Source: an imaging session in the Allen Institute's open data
# A repeating film slowly quiets the uppermost inhibitory cells of visual cortex, and new footage restores them in seconds

This mouse ran for 76 minutes almost without a break, about 1.2 kilometres in all, while it watched films. A third of the way through, one film began to repeat. Over the next 27 minutes the inhibitory neurons just under the surface of its primary visual cortex grew steadily quieter. Those 200 to 300 µm further down mostly held their level, and a few cells scattered through the depths became more active. Then new footage appeared, and the uppermost cells recovered in about three seconds what they had taken nearly half an hour to lose.

Slow changes of this kind are usually hard to interpret, because a bored mouse tends to stop running, and stopping alters inhibition by itself. This mouse kept going, so the effect of repetition can be separated from the effect of standing still.

## The circuit and the experiment

Other work has divided cortical inhibitory neurons into families with different targets. Parvalbumin cells inhibit the cell bodies of excitatory neurons. Somatostatin cells are driven by local excitatory activity, and many send axons up to layer 1, where they inhibit the tips of excitatory dendrites. VIP cells, common in upper layer 2/3, inhibit somatostatin cells. Layer 1 has its own inhibitory neurons, many marked by the gene NDNF. They receive feedback from other cortical areas, input from higher-order thalamus and acetylcholine, and they supply long-lasting inhibition to the same dendritic tips.

In this three-month-old male, inhibitory neurons of all families made the calcium indicator jGCaMP8s. A two-photon microscope followed eight planes, each 400 µm square, from 42 to 318 µm deep, about 9.5 times a second. The top plane lies nominally in layer 1, though it may graze layer 2, and the lowest near the border of layers 2/3 and 4. The planes held 552 cells, counting once those visible in two planes. Nothing in the recording tells which family a cell belongs to.

The mouse had no task. It saw 26 minutes of clips shown once each, then one 81-second film 20 times in a row (the loop), then 24 more minutes of once-only clips. "New" here means new within the session. The cells and the running both responded two seconds after the logged film times, matching a blank lead-in, and times below allow for this. Activity means fluorescence, usually as a percentage of the cell's own level during new clips once slow drift is allowed for. These are not percentages of firing rate.

## The uppermost cells fade as the film repeats

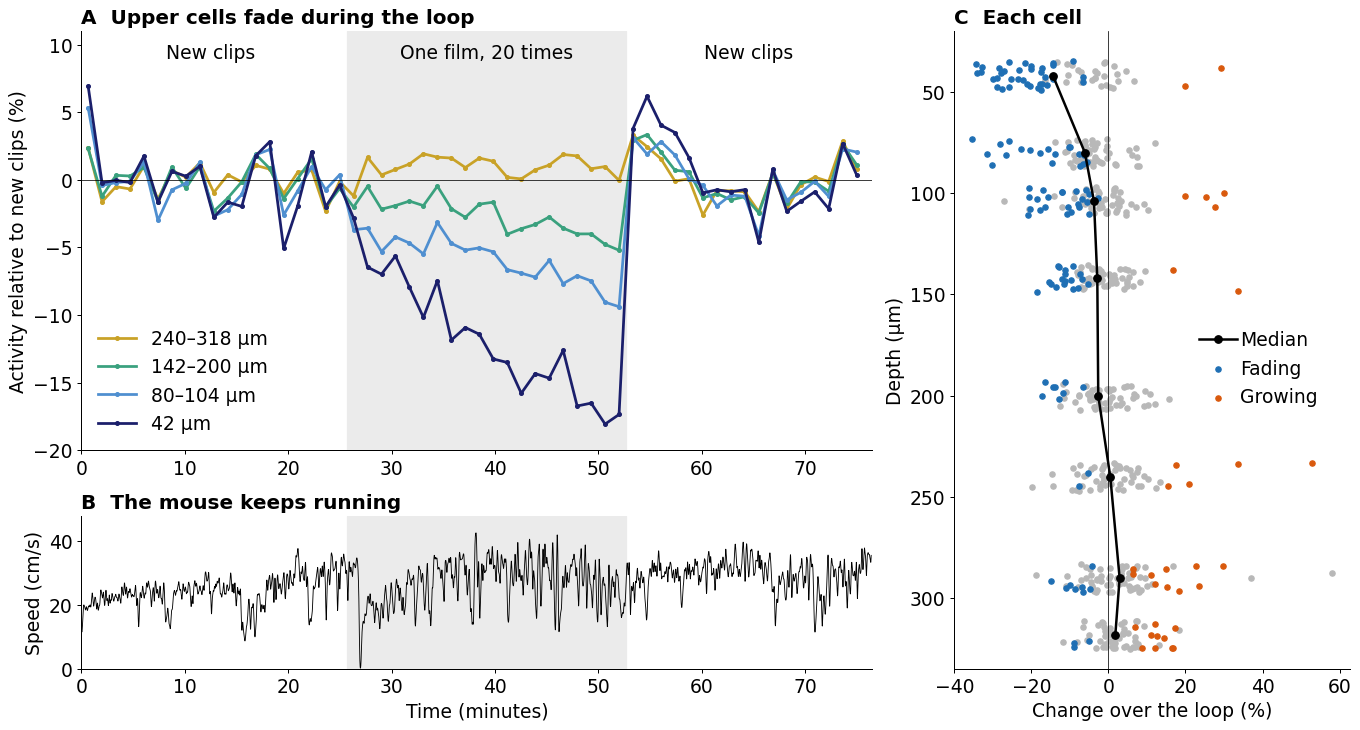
The 64 cells at 42 µm treated the first showing much like any other clip, with a median activity 3% below their usual level. By the last three showings they were 18% below it, and the decline had not clearly levelled off (panel A). For scale, the same cells sat 15% and 26% below their usual level in the few seconds without film at the start and end of the session. Repetition had removed much of the lift that films normally gave them.

The effect shrank quickly with depth (panel C). From the first showing to the last three, the median cell lost 14% at 42 µm (9–16%, depending on how cells are counted and drift is judged), 6% at 80 µm and 3–4% between 104 and 200 µm. At 240 µm and below it stayed within about 2% of its starting level. In all, 117 cells (21%) declined consistently over the loop and rose again afterwards. These fading cells made up 56% of the top plane but only 6% of the three deepest planes.

Slower running does not explain the loss. The mouse averaged 28 cm/s in the first showing and 25 cm/s in the last three. At the same moments of the film and at matched speeds, the top cells still lost 14%. Nor does time alone explain it, since the equally long run of new clips before the loop left the top plane's median brightness unchanged.

The likeliest candidates for the fading cells are NDNF cells at the top and VIP cells just beneath. In auditory cortex, NDNF cells respond less to sounds that have been repeated without predicting anything (Abs et al., 2018, PMC6226614). In visual cortex, VIP cells are driven by novel images and suppressed by familiar ones (Garrett et al., 2020, PMC7043888). Those studies compared experience across days. Here a similar change built up within a single sitting.

## A small, scattered group grows instead

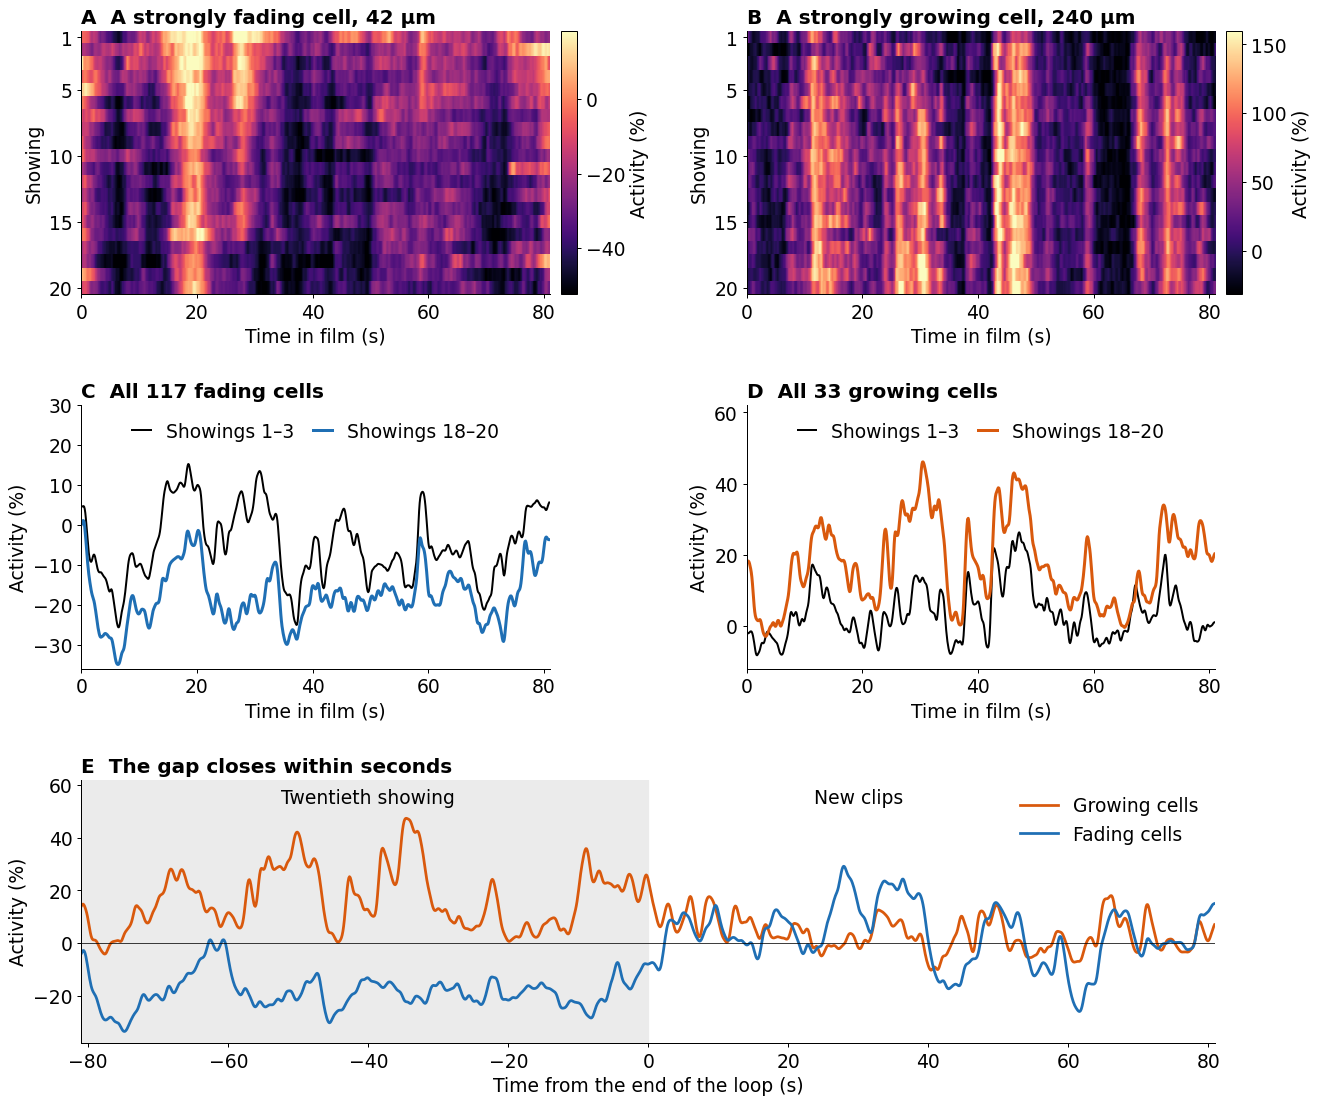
Thirty-three cells (6%) did the reverse, rising over the loop and falling when it ended. Their median gain was 17% and the largest was 53%. The cell in panel B responded modestly to the first showing and later reached about two and a half times its usual fluorescence in its preferred scenes. About half of the group's rise came between the first and second showings, although the mouse also ran unusually slowly during the second.

The count of 33 is soft, and so is the group's apparent depth. Twenty-five lay at 240 µm or deeper, but many of these gained only modestly and were brightening all session, probably as they drifted into focus. A stricter measure compares each end of the loop only with the clips next to it. By that measure, 21 cells in the whole population gained more than 10% and dropped by more than 10% when the loop ended. These clearest growers occurred in every plane, and only eight lay at 240 µm or deeper, the same share as for all cells.

The fading and growing groups both changed most in particular scenes (panels C and D). In the clearest passage, 25 to 33 seconds into the film, the fading cells lost 25 percentage points between early and late showings while the growing cells gained 26. Between 62 and 67 seconds the changes were only 8 and 5 points. Across the film, gains and losses tended to mirror each other (correlation −0.54). This was only borderline against chance, partly because both changes were largest wherever the film drove the whole population hardest.

Somatostatin cells are the natural guess for the growers. In layer 4 of visual cortex they become more active as a grating grows familiar over days, while parvalbumin cells are suppressed (Hayden et al., 2021, PMC8287992). The deep planes here should contain many parvalbumin cells, yet they showed no general decline, so that part may need longer than 27 minutes.

## New footage undoes the change in about three seconds

When the loop ended, the gap between fading and growing cells closed after about three seconds (panel E above). The top cells were 11% below their usual level in the last five seconds of the loop, and 6% above it five to ten seconds into the new clip. The growing cells settled over the following tens of seconds.

The recovery lasted. Comparing the four minutes after the switch with the four before, with no allowance for drift, the median top cell brightened by 24%. At 46 other points in the session the same comparison never exceeded 6%. Across all depths, 206 cells rose by more than a tenth, against at most 44 at any of those other points. Every plane slightly overshot its usual level, by 1–4%, for the first few minutes. The mouse also sped up, from 25 to 28 cm/s, but nine-tenths of the top cells' rise remained at matched speeds.

Bleaching cannot reverse like this, and neither can a slow slip of focus. The focus did slip, and the cells visible in two neighbouring planes show what that does. In 62 of 79 such pairs of views, one view brightened over the session while the other dimmed. Yet the two views agreed on the direction of change over the loop in 66 pairs, and on the direction of the jump at its end in 75. In the top plane the jump was also about twice as large in the cell bodies as in the surrounding tissue.

The fading cells were therefore not exhausted. The synapses carrying that particular film may have weakened, something may have held the cells down while it repeated, or the new clip may simply have roused the mouse. The loop ended only once, so the three seconds is a single observation and depends partly on the footage: even late in the loop, one scene briefly lifted the top cells to their usual level.

## A cell's earlier partners predict which way it will go

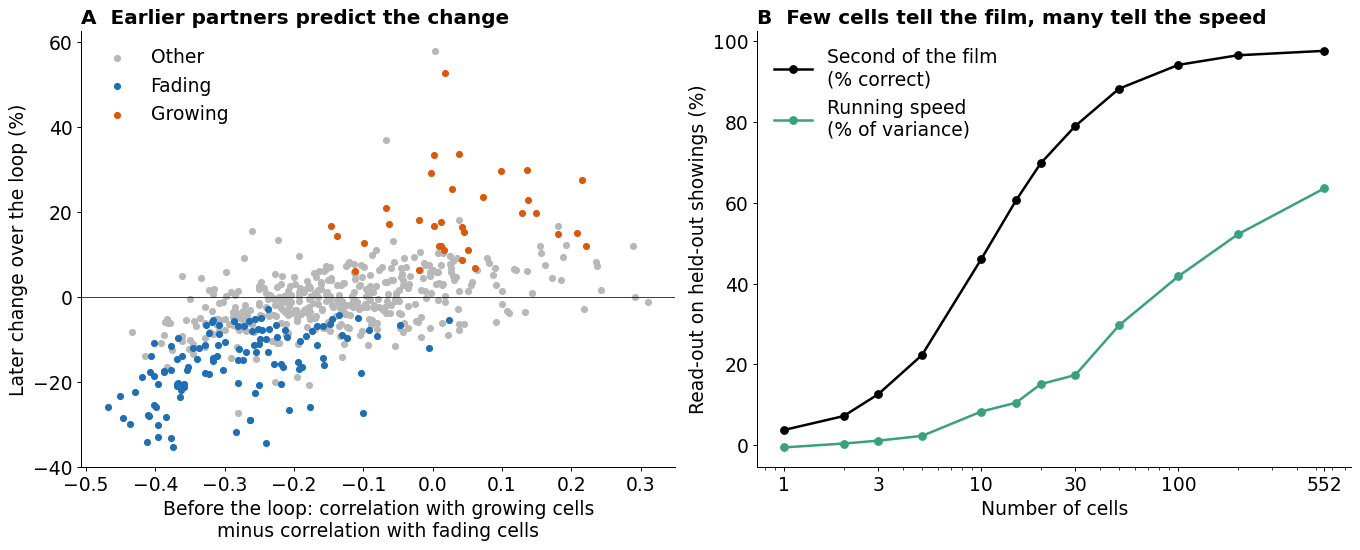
The division existed before the loop began. During the first 26 minutes of new clips, the cells that would later fade already rose and fell together, with a mean pairwise correlation of 0.37, against 0.19 for all pairs. Future growing cells were only loosely tied to each other (0.13), and still less to the future fading cells (0.09).

The more closely a cell had followed the future growing cells rather than the fading ones, the more it later gained (panel A; rank correlation 0.66). This held among cells at the same depth (0.56), and among the 402 cells that belonged to neither group (0.48). The two groups are thus the ends of a continuum, probably set by cell type and shared input.

From moment to moment, the fading group moved closely with the rest of the population (correlation 0.81, with the film's contribution set aside), while the growing group stood apart. Its slight opposition to the fading group (−0.18) vanishes if a little less light from the surrounding tissue is subtracted. The 21 clearest growers opposed the fading cells more firmly (−0.2 to −0.4, depending on that subtraction, and negative in at least 18 of 20 showings). Known wiring could produce this: somatostatin cells inhibit NDNF cells (Abs et al., 2018), and somatostatin and VIP cells inhibit each other.

One result favours a less specific explanation. The population's strongest shared fluctuation from showing to showing engaged most cells, but the fading ones most strongly, and its pattern across cells resembled the pattern of fading (correlation 0.59). That fluctuation was almost unrelated to running speed and could be arousal. The mouse may have lost interest while its legs kept going, withdrawing acetylcholine or other drive from layer 1. No pupil measurement was available to test this, so the session cannot separate a memory held in visual cortex from a loss of attention imposed from elsewhere.

## Twenty cells can usually tell which second of the film is playing

Through all of this the inhibitory cells followed the film closely. All 552 repeated their time course more faithfully than chance, and the film accounted for 52% of the median cell's half-second fluctuations within a single showing. Much of the response was shared. One common time course carried 35% of the repeatable signal, and only six cells ran clearly against the crowd. This is expected of neurons that pool input from many excitatory neighbours.

The differences between cells were nevertheless very informative (panel B above). On held-out showings, ten randomly chosen cells identified the correct second out of 81 in 46% of cases, where chance is 1.2%. Twenty cells reached 70%, fifty reached 88% and the whole population 98%. The population's average activity alone managed 5%. The top plane was about as informative as any other: twenty of its cells scored 66%, within the range of 63–74% across planes.

Repetition left this code largely intact. A read-out learned from the first five showings was 91% correct on the last five, against 96% for one learned from the five just before them. Sets of twenty growing cells improved from 58% early in the loop to 70% late, much of that by the third showing, while sets of fading cells slipped from 53% to 49%. Repetition seems mainly to adjust how strongly cells respond, leaving each with much the same preferred scenes.

## The film also steers the mouse's running

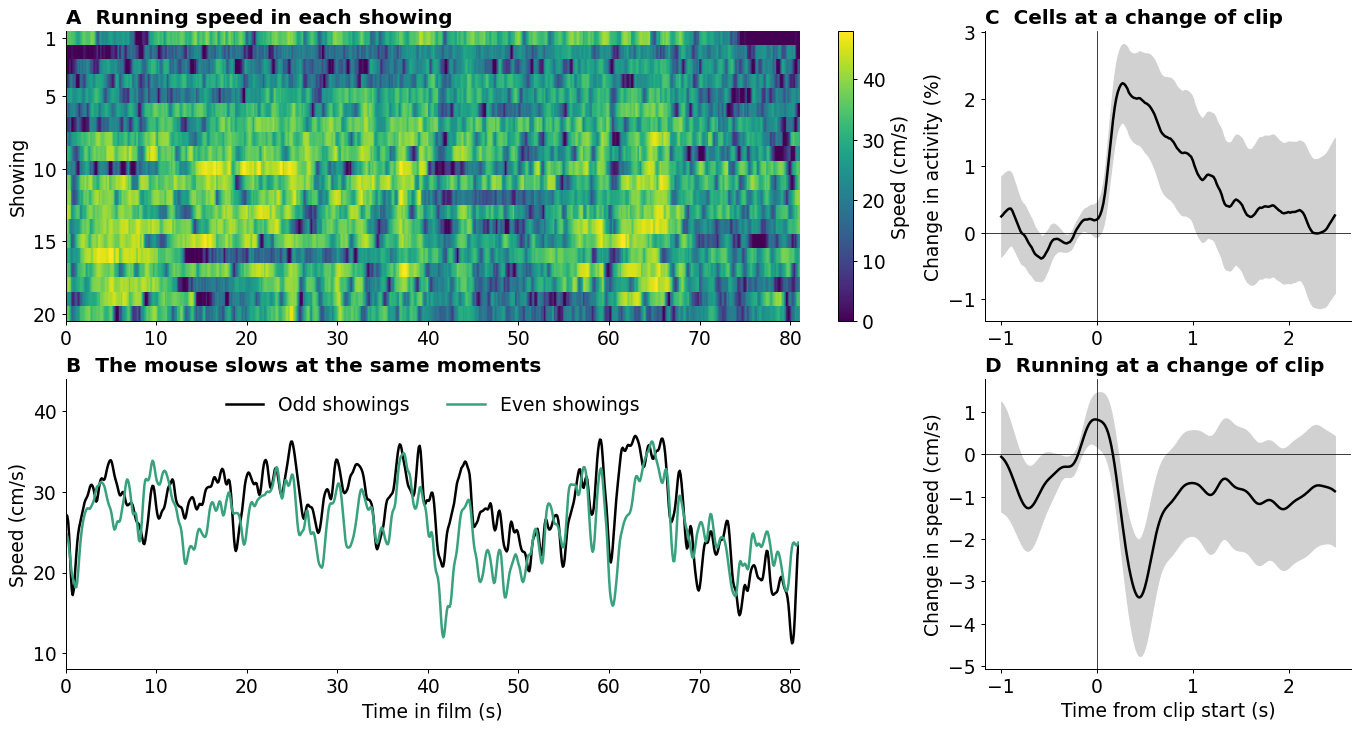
Although nothing rewarded it, the mouse slowed and sped up at the same points of the film on different showings (panels A and B). The average speed profiles of odd and even showings correlated at 0.66, and the film accounted for 12% of the variation in speed within a showing. Sharp slowdowns recurred near 1, 42 and 60 seconds.

This behaviour did not fade with the uppermost cells. Single showings resembled each other as much in the last five (mean correlation 0.21) as in the first five (0.17), although the pattern itself shifted, so that early and late showings had little in common (0.02). The mouse was still reacting to the screen late in the loop, which argues against its having simply stopped looking.

At the 54 starts of once-only clips (panels C and D, mean and standard error), inhibitory activity began to rise within about 0.1 seconds, peaked 2% higher at a quarter of a second, and had largely subsided by a second and a half. Running dipped slightly later, by about 3 cm/s at 0.4 seconds. The dip was only borderline against chance, appearing at 32 of the 54 changes and owing most of its size to about ten sharp slowdowns. It may be an occasional orienting pause, driven through cortex or by a parallel route through the midbrain.

## Speed matters little to single cells once the mouse is running

The mouse exceeded 5 cm/s for 97% of the session, with a median of 28 cm/s. Within that range, and with the film's contribution set aside, 35% of cells were reliably more active at higher speeds and 13% were less active. Each cell's preference was fairly stable between the two halves of the loop (correlation 0.72). The effects were small, however. Nine cells in ten changed by between −2.1% and +2.5% per 10 cm/s, and speed explained only 0.5% of the median cell's remaining variation. A cell's sensitivity to speed did not predict whether it would fade.

Many weak signals still added up. Twenty cells recovered 15% of the variance in speed that the film did not explain, a hundred recovered 42%, and all of them 64%. Movement of the brain may contribute, but the two views of one cell agreed in sign in 62 of 79 pairs, which up-and-down movement would not produce.

The mouse made one real stop, of about eight seconds, at the end of the first showing. During it, 88% of cells were less active than at the same point of the next five showings, by a median of 12%, and the drop appeared at every depth. This single event agrees with reports that running raises the activity of VIP, somatostatin and parvalbumin cells alike during visual stimulation (Pakan et al., 2016, PMC5030095). It suggests that these cells care much more about whether the animal runs than about how fast. It also differs from the effect of repetition, which largely spared the deep cells.

## What the circuit may be doing

In this one mouse, the inhibitory population carried a precise record of what was on the screen together with a slow signal that tracked how long one film had been repeating. The median cell lost only about 2% over the loop, though it rose about 6% when new footage returned. The slow signal was mainly a retreat of the most superficial cells, with an advance of a few cells scattered through the depths.

A reasonable guess, in line with a proposal by Abs and colleagues, is that control of the excitatory dendrites in layer 1 changes hands. While footage is new, inhibition there comes largely from layer 1 cells that answer to feedback and arousal. As it becomes familiar, locally driven somatostatin cells take over and suppress them. Testing this would require the molecular identity of these cells, a record of the pupil, and a return to the old film after the new clips. If the top cells quietened again at once, the brain would have remembered the film.

